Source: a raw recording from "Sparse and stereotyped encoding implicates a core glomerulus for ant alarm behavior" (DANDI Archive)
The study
The authors image the antennal lobe, the first smell centre of the brain, in living clonal raider ants (Ooceraea biroi) to ask how alarm pheromones are represented across its glomeruli and how alike this is between individuals. Ants received alarm pheromones, general odorants or paraffin oil (control).

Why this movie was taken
It is one recording of the general odorant set. A 60-day-old worker (ObirOrco-QF2, 15xQUAS-GCaMP6s, ie1-DsRed) received 48% 3-hexanone from 2.3 to 7.3 s. GCaMP6s in olfactory sensory neuron axons brightens as calcium rises. Right lobe, two-photon; up lateral, right anterior, though the picture may be rotated or mirrored. Left panel: fluorescence, dim planes brightened. Right panel: rise over the first two volumes, black 0% or less to white +311%; falls are not shown, and tissue movement or depth drift can cause speckle, patches or bright edges. Both are maximum projections of 8 of 33 planes (35-140 µm deep), so depth is lost. Sideways movement was corrected per plane; bleaching was not. 40 volumes, about 1.2 s apart, 0-47.18 s; 0.385 µm per pixel.

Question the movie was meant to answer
Does fluorescence in the antennal lobe change around the 3-hexanone stimulus, and if so where, when and for how long?

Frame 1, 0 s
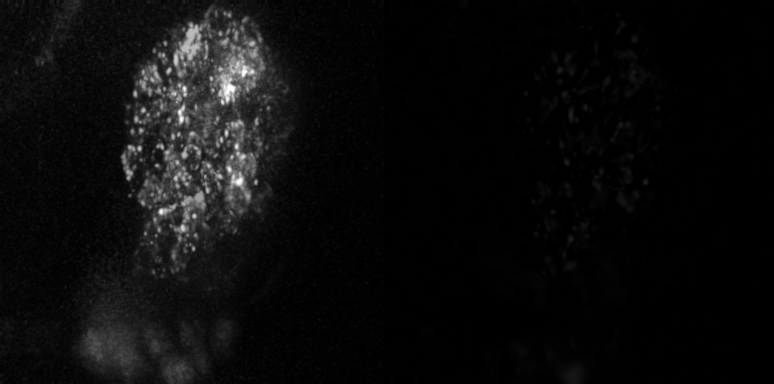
The antennal lobe is at rest here, before 3-hexanone arrives at 2.3 s. Olfactory sensory neurons in the antenna send axons into this lobe, where, as known from insects generally, those expressing the same receptor converge on the same glomerulus and synapse onto projection neurons and local interneurons. Orco is the co-receptor that odorant receptors need to form odour-gated cation channels, so the Orco driver puts GCaMP6s in most of these sensory neurons. Their odour-driven spikes open voltage-gated calcium channels in the terminals, and GCaMP6s brightens. The signal therefore reports sensory input, not the output of the unlabelled projection neurons.

The labelled terminals fill an oval lobe with fine bright puncta, some arranged as rings around darker cores, probably axons wrapping single glomeruli. Brighter clusters probably combine denser terminals, more indicator and higher resting calcium, so they do not show activity by themselves. The blurred bodies beyond one end of the lobe cannot be identified from this frame.

The change map holds only faint, scattered specks, as expected because this volume is part of its own baseline. The test is whether the ketone recruits a few glomeruli or many, and how long their calcium stays raised.

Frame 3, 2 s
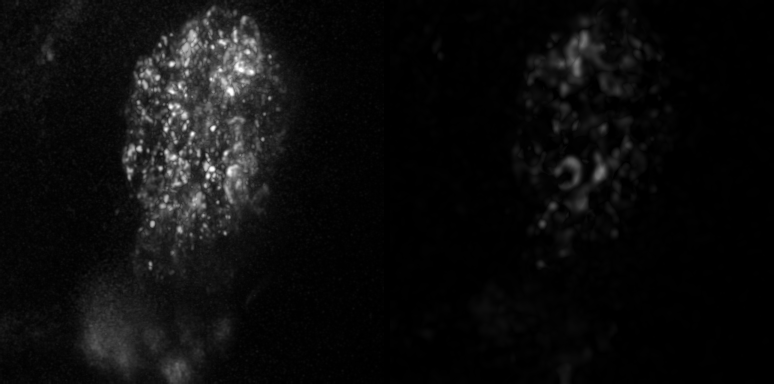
The lobe shows no clear odour response yet. This volume, about 2.4 s, falls right at valve opening, and 3-hexanone must still reach the antenna, open Orco channels and drive spikes into the terminals before GCaMP6s can brighten, so at most the earliest rise could be caught here.

Sensory terminals now show modest apparent gains scattered through the lobe, strongest in a crescent, a neighbouring patch and a cluster near the lobe's far end. However, the terminals themselves look rearranged: the rings around darker cores have largely gone and the formerly bright cluster near that end has broken up. Calcium would brighten terminals in place, so the brain has probably shifted in depth, bringing other parts of the glomerular shells into the imaged planes. Much of this shift had already happened by 1.2 s, before the valve opened, so the odour cannot have started it. The crescent fits a shifted shell edge, and a similar crescent and patches appear in this ant's propionic acid recording, so they are not a sign of 3-hexanone input. A real response should persist and strengthen as whole glomeruli.

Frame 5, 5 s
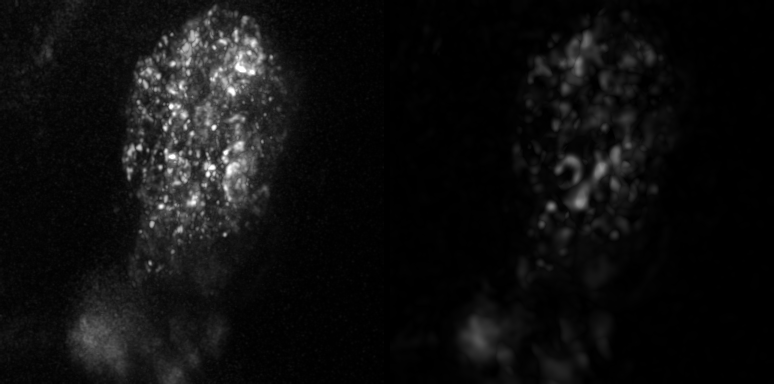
The odour is now on, and a first faint calcium rise probably begins in sensory terminals at the lobe's centre. By about 4.8 s, some 2.5 s after valve opening, a broad glow there has gained roughly 40% over baseline. These terminals had stayed flat through the shifts of the earlier volumes, so displacement alone is a poor explanation. Two other ants given the same 3-hexanone stimulus also begin to rise at about 4.8 s, a delay that fits odour travel, spiking and the slow indicator.

The more conspicuous gains are less credible. Two patches beside the crescent strengthen and begin to join, but the one nearer the lobe's middle had already brightened before the valve opened and is flat from 2.4 s. The crescent hardly changes, and much the same pattern appears in this ant's propionic acid recording. Displaced glomerular tissue explains it better than 3-hexanone opening Orco-containing channels in one or two receptor classes. Terminals along the adjacent lobe edge brighten too, as the puncta rearrange again and the blurred bodies outside the lobe change, so depth is still shifting. Most of the lobe shows no comparable increase, so there is no sign of broad recruitment.

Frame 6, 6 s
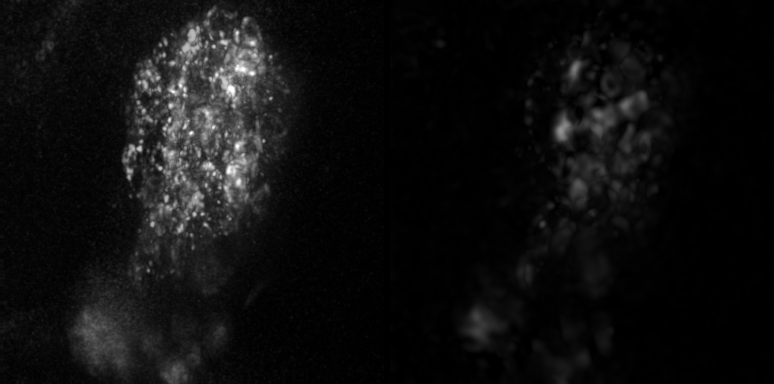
Sensory terminals in the middle of the lobe now respond while the odour is still on at about 6.0 s. Within one volume a site bordering a silent strip of terminals jumps from roughly 25% to 140% over baseline. A central cluster facing it roughly doubles its gain to about 65%, and a wedge-shaped patch beyond that appears at a similar level. This timing fits Orco-dependent spiking loading calcium into the terminals of several receptor classes.

The tissue moves in depth in the same interval, but in a direction that makes displacement a weaker explanation. The puncta return closer to their arrangement at 1.2 s, within the baseline period, and the crescent vanishes with that return, as a shifted shell edge should. Of the two joined patches, the one nearer the narrow end survives as a dimmer, broader area, while its partner falls by more than half, so most of their earlier gain was also displacement. The new sites were flat through the larger shifts before this, so tissue returning toward baseline should not have brightened them. A gain toward the far end is less certain, because that region had already brightened around valve opening. Persistence in a stable arrangement, then decay after offset, would confirm calcium.

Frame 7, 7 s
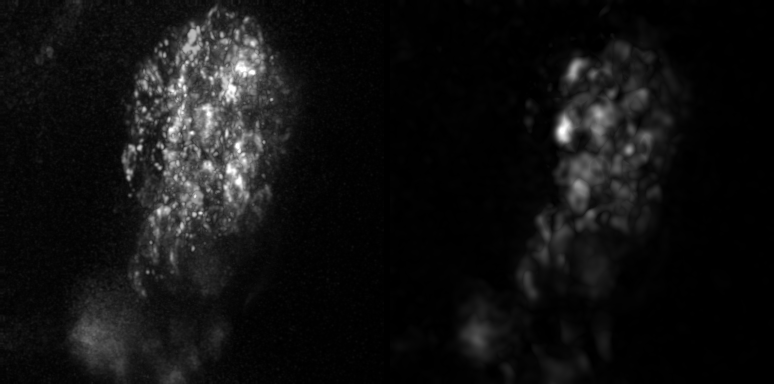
Several groups of sensory terminals keep loading calcium in response to 3-hexanone. At about 7.3 s, right at valve closure, the site bordering the silent strip becomes the strongest on the map, at about 260% over baseline. This 'edge site' marks the edge of the responding territory, not of the lobe, since labelled terminals continue about 17 µm beyond it. The central cluster and the oval area toward the narrow end roughly double. All stay in place for a second volume while most puncta keep their arrangement, which remains close to that of the baseline volumes. That fits continued spiking in several receptor classes, with slow GCaMP6s letting the signal build over seconds.

Growth is uneven: the wedge-shaped patch across from the edge site does not grow, and the blurred bodies outside do not brighten along with the lobe, arguing against a general rise in brightness. The far-end patch strengthens too, but a similar region also brightens in this ant's propionic acid recording, so it is weaker evidence. Elongated terminals reappear at the narrow end and extend it, so some depth movement may add to the gains there. Decay after offset is the next test.

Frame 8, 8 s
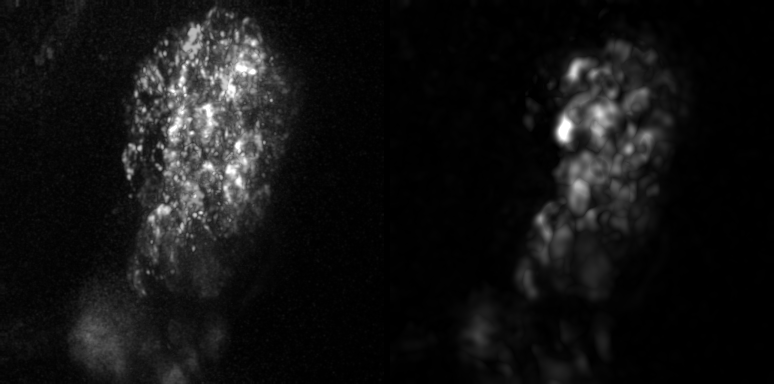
Sensory terminals keep gaining signal at about 8.5 s, roughly 1.2 s after the valve closed, so the expected decay has not begun. The edge site, already the strongest, brightens further and spreads slightly. The central cluster strengthens around it, and the oval area toward the narrow end now fills a sharply bounded, glomerulus-sized shape. Most puncta hold their places, and the gap between edge site and central cluster stays dark, so the gain is selective. The largest blurred body outside fades meanwhile, which argues against overall brightening, though it could also reflect residual depth drift.

This third volume of growth in a nearly stable arrangement strengthens the case for calcium entry in several receptor classes. A rise outlasting the valve is plausible: 3-hexanone probably lingers in the air stream and around the antenna, sustaining spikes, and GCaMP6s responds slowly. Slow drift could still add to it, especially at the narrow end, where gains also grow. A delayed decay in place remains the deciding test.

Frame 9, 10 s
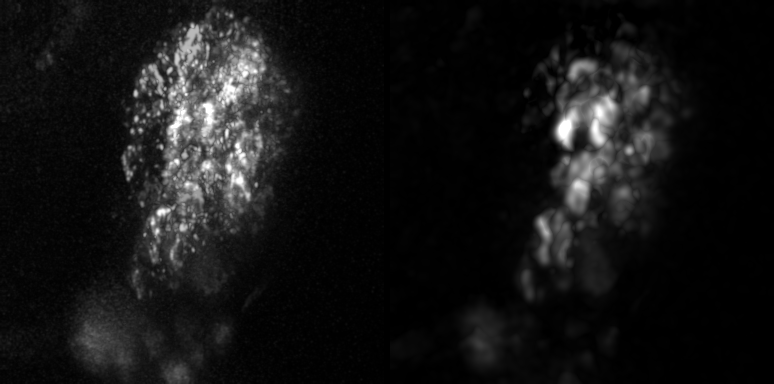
Sensory terminals around the centre of the lobe still hold a raised signal at about 9.7 s, some 2.4 s after valve closure, so there is no general decay yet. The edge site stays the strongest and broadens, while the central cluster brightens into an arc facing it across the dark gap. The pair could be two active glomeruli, or axons on opposite sides of one glomerular shell. The oval area keeps its place and roughly its strength, a persistence that fits lingering ketone and slow calcium clearance.

Tissue displacement is again mixed in, however. The puncta regroup into streaks toward the far end, a dark strip opens along one side, and a thin fibre appears beyond the narrow end. The far-end patch dims and changes shape at the same time, so its loss cannot be read as decay, nor can the sharper gains at the narrow end or a new glomerulus-sized patch across from the oval be read as recruitment. The sites that persist through the shift remain the best candidates for odour-driven input.

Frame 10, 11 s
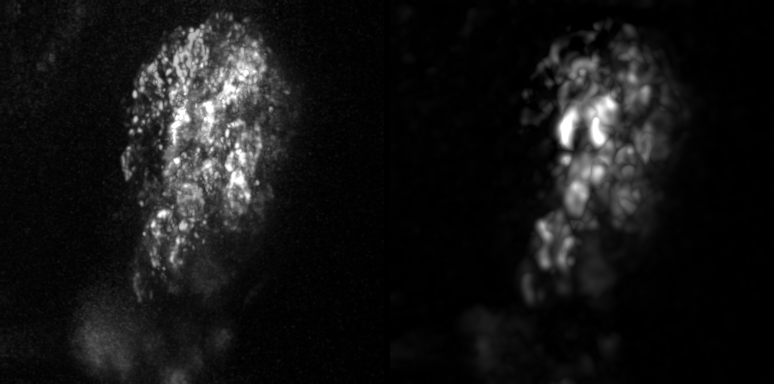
Sensory terminals around the lobe's centre reach their peak signal at about 10.9 s, some 3.6 s after valve closure. The arc facing the edge site brightens to the map's ceiling, which the edge site had already reached. That site lengthens, but its terminals are no longer brighter than at 9.7 s, so its calcium may already have levelled off. The gap between them is still dark. The oval area strengthens slightly and now coincides with a recognisable ring of puncta, which supports its being one glomerulus. A peak after closure fits lingering ketone sustaining spikes plus slow calcium clearance. However, the puncta are now far from their arrangement at 1.2 s, within the baseline period, so displaced terminals may add to the spread of gains.

The main puncta change less than in the last interval, and the largest blurred body outside fades again, so overall brightening is unlikely. Some movement continues: the far-end patch breaks into fragments, the fibre beyond the narrow end fades, and the area across from the oval resolves into ring-like outlines. Small new spots beside the edge site and the oval could be late input or shifted terminals.

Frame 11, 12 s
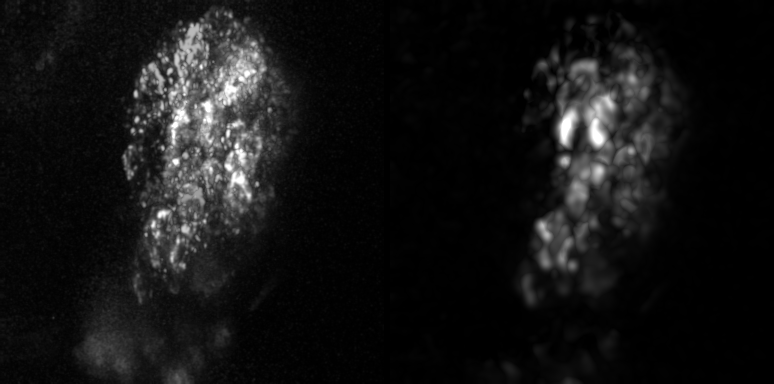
Sensory terminals at the lobe's centre remain raised at about 12.1 s, some 4.8 s after valve closure, but the growth has stopped and the first losses appear. The edge site stays strong, though its brightest part narrows slightly. The arc facing it dims toward the far end while its other end stays bright, and the oval area weakens more clearly. This unevenness could mean calcium is starting to clear from some terminals as ketone leaves the antenna, while others still receive input.

The decay test is not clean, however. The ring of puncta at the oval turns into a cap-like patch, the fibre beyond the narrow end returns, and the bodies outside change shape, so the tissue has probably shifted in depth again. The same shift could explain the fading area across from the oval and the band strengthening toward the far end. The small spot beside the edge site persists, so it is not mere flicker.

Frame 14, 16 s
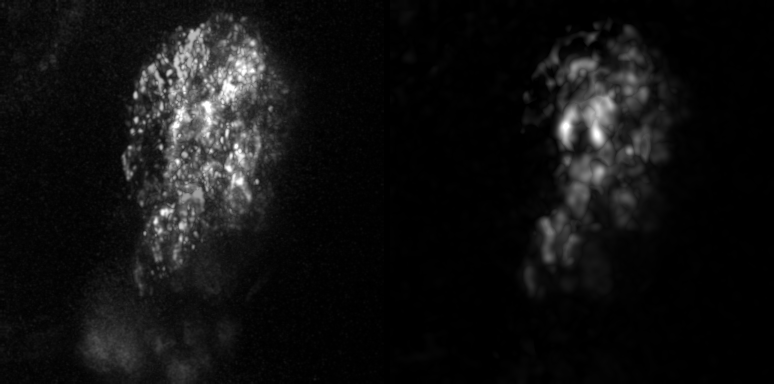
Sensory terminals at the lobe's centre are slowly losing signal, the clearest sign so far of calcium clearing as ketone-driven spiking wanes. From about 12.1 to 15.7 s, 8.4 s after valve closure, the edge site loses about a seventh of its gain in place, and the small spot beside it nearly fades. The bright end of the arc dims only a little, though it began at the map's ceiling, so its true loss may be larger. The main puncta mostly keep their arrangement, making this decay cleaner than the earlier losses. Both central sites remain well raised, so residual odour probably still sustains some input, although the tissue is still displaced from part of the baseline and this could hold part of the gain.

The dimmer halves of the edge site and arc now nearly meet at the far side of the gap, slightly favouring one glomerular shell over two glomeruli. The oval area, which had weakened, holds for two volumes and then drops, ending about a third lower. The far-end band barely changes, which argues against bleaching alone, but the fading fibre and bodies outside show that some depth drift continues, and the narrow end's losses remain ambiguous.

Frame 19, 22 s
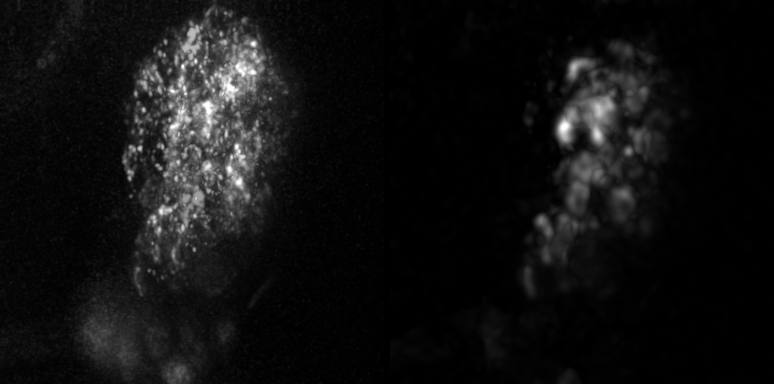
Calcium clearance in the central sensory terminals appears to pause. At about 21.8 s, some 14.5 s after valve closure, the edge site is as raised as at 15.7 s, near 250% over baseline. The bright tip of the arc facing it holds for several volumes, then dims in the last one. A change in a single volume is too little to say whether the two sites belong to different receptor classes.

The tissue meanwhile moves back: the puncta regroup, the dark strip along the lobe's side fills in, and by about 19.4 s the terminals outside the responding sites resemble both baseline volumes better than they did at 15.7 s. The edge site's gain survives this return, which argues that it is not held up by a depth offset. Lingering ketone driving some spiking is more likely, and in fruit flies calcium in sensory axons can also outlast the odour (PMC5960692).

The far-end band brightens into a hook as fragments along the neighbouring edge disappear with the regrouping, so displaced terminals probably contribute there. The narrow-end patches fade modestly, while the area across from the oval condenses into a rounder spot.

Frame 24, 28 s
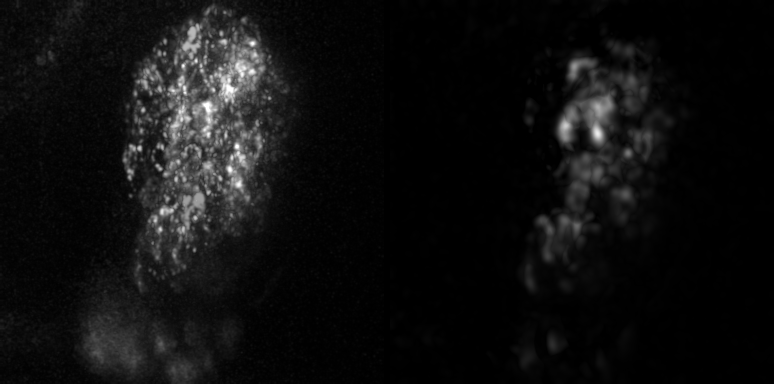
Calcium is clearing from the edge-site terminals, which dim gradually in place from about 250% to 180% over baseline, until the arc's tip is more raised than they are by 27.8 s, some 20.5 s after valve closure. The main puncta largely keep their arrangement and silent terminals elsewhere in the lobe lose only a few percent, so waning input explains this better than bleaching or drift.

The arc tip instead recovers within one volume, at about 23.0 s, then holds near 250%, so its low value at 21.8 s was a brief dip. Terminals of one receptor class should lose input together, so the edge site's steady fade beside a holding tip, some 13 µm away, modestly favours two glomeruli over one shell.

GCaMP6s unbinding takes seconds at most in other neurons, so the tip's plateau needs continued input or slow clearance of calcium from the terminals. The area across from the oval fades unevenly, but the weakening fibre and reshaped bodies outside show that small movements continue.

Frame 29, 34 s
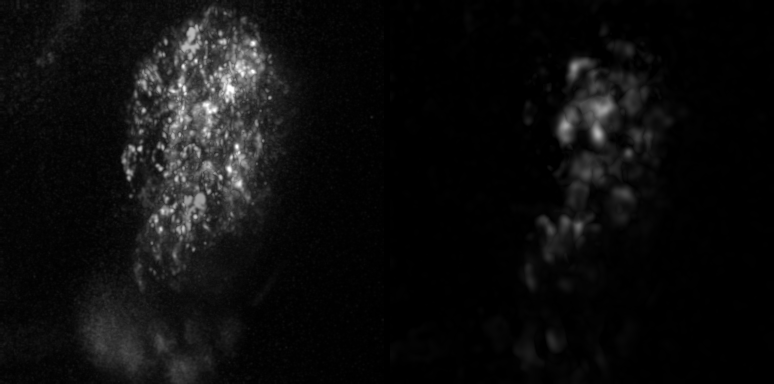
The sensory terminals at the lobe's centre keep losing signal, so calcium is clearing at both central sites by about 33.9 s, some 26.6 s after valve closure. The arc's tip, which had held its plateau, now falls together with the edge site, each losing about a quarter of its gain in six seconds. The main puncta barely move and silent terminals elsewhere dim only slightly, so waning residual input is a better explanation than bleaching or drift. The shared fading is compatible with a single shell but does not settle it.

The far-end hook nearly holds, so its time course differs from that of the central sites; displaced terminals or a slower input could explain that. The narrow-end patches fade unevenly, and the oval area loses more than a third of what remained. The area across from the oval becomes a rounder, glomerulus-sized spot without net gain, which is more likely reshaping by depth drift than new recruitment. The fibre and outside bodies fluctuate between volumes, confirming small movements. The puncta nevertheless match the baseline volumes about as well as those match each other, so a depth offset is a poor explanation for the central signal that remains.

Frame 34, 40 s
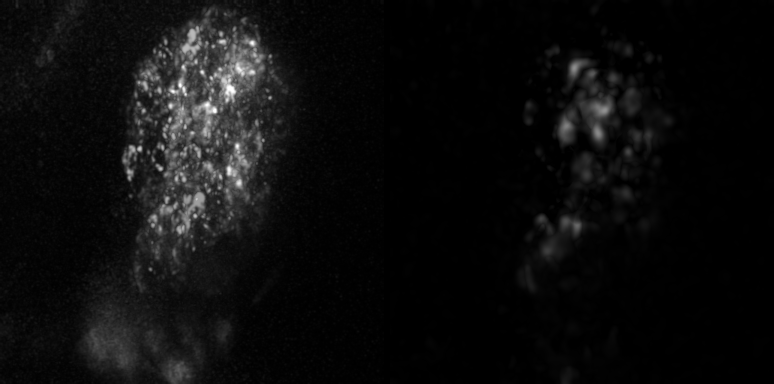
Calcium continues to clear from the central sensory terminals, which lose another fifth to a quarter of their gain by about 39.9 s, some 32.6 s after valve closure. The edge site and the arc's tip dim together in place while most main puncta hold their positions, and the far-end hook scarcely changes. Such a long tail is hard to explain by indicator kinetics alone. The puncta still match the baseline arrangement well, so lingering ketone or slow calcium removal from the terminals is more likely than a lasting depth offset.

The oval area fades almost to baseline, to little more than 10% above it. Its ring of puncta also becomes less distinct late on, so drift may contribute, but this is the first of the strong sites to lose nearly all its gain, and it suggests that different receptor classes lose their input, or clear calcium, at different rates.

The glomerulus-sized spot across from the oval fades with small fluctuations between volumes. The fibre beyond the narrow end also comes and goes, so slight back-and-forth tissue movement probably causes some of this, and the spot remains a weak candidate for a responding glomerulus.

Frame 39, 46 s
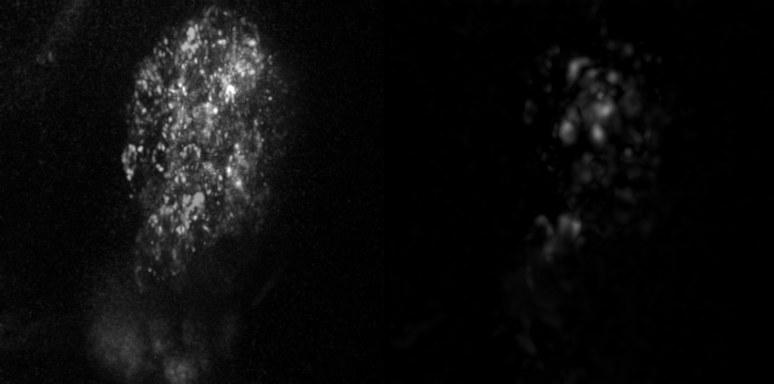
The central sensory terminals are still raised at about 46.0 s, some 38.7 s after valve closure, as calcium clears slowly. The edge site loses about another seventh, to roughly 90% over baseline, while the arc's tip barely changes near 135%. The weaker gains around these compact peaks thin. Most main puncta hold position, and they still resemble the baseline volumes about as well as those resemble each other, so displaced tissue does not easily account for the residue.

The oval area stays within about 10% of baseline and breaks up although its ring of puncta is distinct again. A missing ring therefore cannot explain its loss, which favours waning input there and gives one site whose response has essentially ended.

The narrow end loses gain late, as its elongated terminals dim. The bodies outside brighten around 43.6-44.8 s, then fade, which fits tissue still moving slightly in depth, and the fading spot across from the oval again fluctuates.

Overall, the movie supports a localized rise during the odour that outlasts it, ending at the oval but not at the central sites.

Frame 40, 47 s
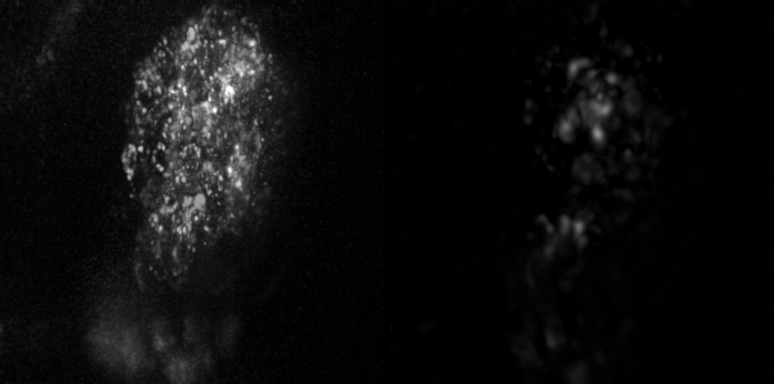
The central sensory terminals do not return to baseline before the recording ends at about 47.2 s, some 39.9 s after valve closure, and this last volume adds no clear step of calcium clearing. The edge site dims and spreads to about 80% over baseline while the arc's tip about holds near 145%, differences no larger than earlier flicker between volumes.

Slight tissue movement could explain this as well as a change in input. Most main puncta keep their places, but the fibre beyond the narrow end nearly disappears, and the bodies outside regain some signal. The narrow-end gains split into finger-like patches without an overall loss, so the late dimming there was probably partly movement rather than decay.

The in-place rise from about 6 s to a peak near 11 s and slow decline afterwards remain the best evidence that several groups of terminals received 3-hexanone input. A repeat of the same stimulus in this ant again raises the central cluster, more weakly, but not the edge site, so only part of the pattern is confirmed. The central residue shows no measurable end. A lasting depth offset is an unlikely source, but lingering input and slow calcium removal cannot be told apart here.

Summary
Olfactory sensory neurons carry odour signals from the antenna into the antennal lobe, where their terminals form glomeruli. Odour-gated, Orco-containing channels drive spikes, the spikes let calcium into the terminals, and GCaMP6s brightens. This movie therefore reports input to the lobe.

At 0 s the terminals showed no response. Puncta rearranged before and around valve opening, showing that the tissue had moved in depth, and the early crescent and patches came from this: they also appear in the same ant's propionic acid recording. A faint central rise began at about 4.8 s. At 6.0 s the tissue swung back toward its baseline arrangement just as the edge site jumped to about 140% over baseline. The edge site, the arc facing it and an oval area toward the narrow end then grew mostly in place, with the whole response peaking near 11 s.

The tissue was displaced again from about 10 to 18 s, then returned. From there on the puncta resembled the baseline volumes about as well as those resembled each other, yet the central gain persisted. From about 22 s the edge site lost half its gain every 16 s or so and the arc's tip somewhat more slowly, ending near 80% and 145%. The oval was almost back to baseline by 40 s.

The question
Yes, locally. Fluorescence rises around the 3-hexanone stimulus, most credibly at the edge site and facing arc, then the oval area. The rise starts between 3.6 and 6.0 s, at most 3.7 s after the valve opened; two other ants given the same odour also begin at about 4.8 s. Growth continues after valve closure, which fits lingering ketone and slow indicator kinetics. The oval's rise lasts about 35 s, while the central rise exceeds the recording.

Several glomeruli probably respond, in line with other work on ants of this age, where 48% 3-hexanone activates several glomeruli without the very broad response of young ants (PMC11265976). Their exact number stays unresolved, because depth movement adds patches. In the same ant, propionic acid leaves the edge site and arc nearly flat for the first 18 s, and a second 3-hexanone recording raises the centre again, to about 95%, but not the edge site. The map hides decreases, so inhibition cannot be judged, and it is clipped at +311% near the peak. No paraffin oil recording was compared.

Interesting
1. The edge site faded between 21.8 and 27.8 s while the arc's tip, 13 µm away, held, and only the arc's side of the pair rose in the repeat. They may be two glomeruli with different receptor sensitivity or adaptation, or two sides of one shell seen at different depths. Confidence in two glomeruli is low to moderate. Single-plane traces, an anatomical glomerulus map and a concentration series could separate these.

2. Puncta ring darker cores at 0, 28 and 47 s. Sensory axons may terminate in an outer glomerular shell, as in honeybees, leaving cores to other neurites. Confidence is moderate for the rings but low for the core's identity. Synaptic staining and labelled projection neurons would test it.

3. The lobe moved before the valve opened, again during and after the odour, then returned. The first shift cannot be a reaction to the odour, and similar early shifts occur in this ant's other recordings, so spontaneous movement through muscle contraction or haemolymph pressure, or settling at the start of imaging, is more likely. Confidence is high for movement but low for its cause. Filming the body, recording a calcium-independent fluorophore in the same axons and comparing paraffin oil trials would test this and separate displacement from calcium.

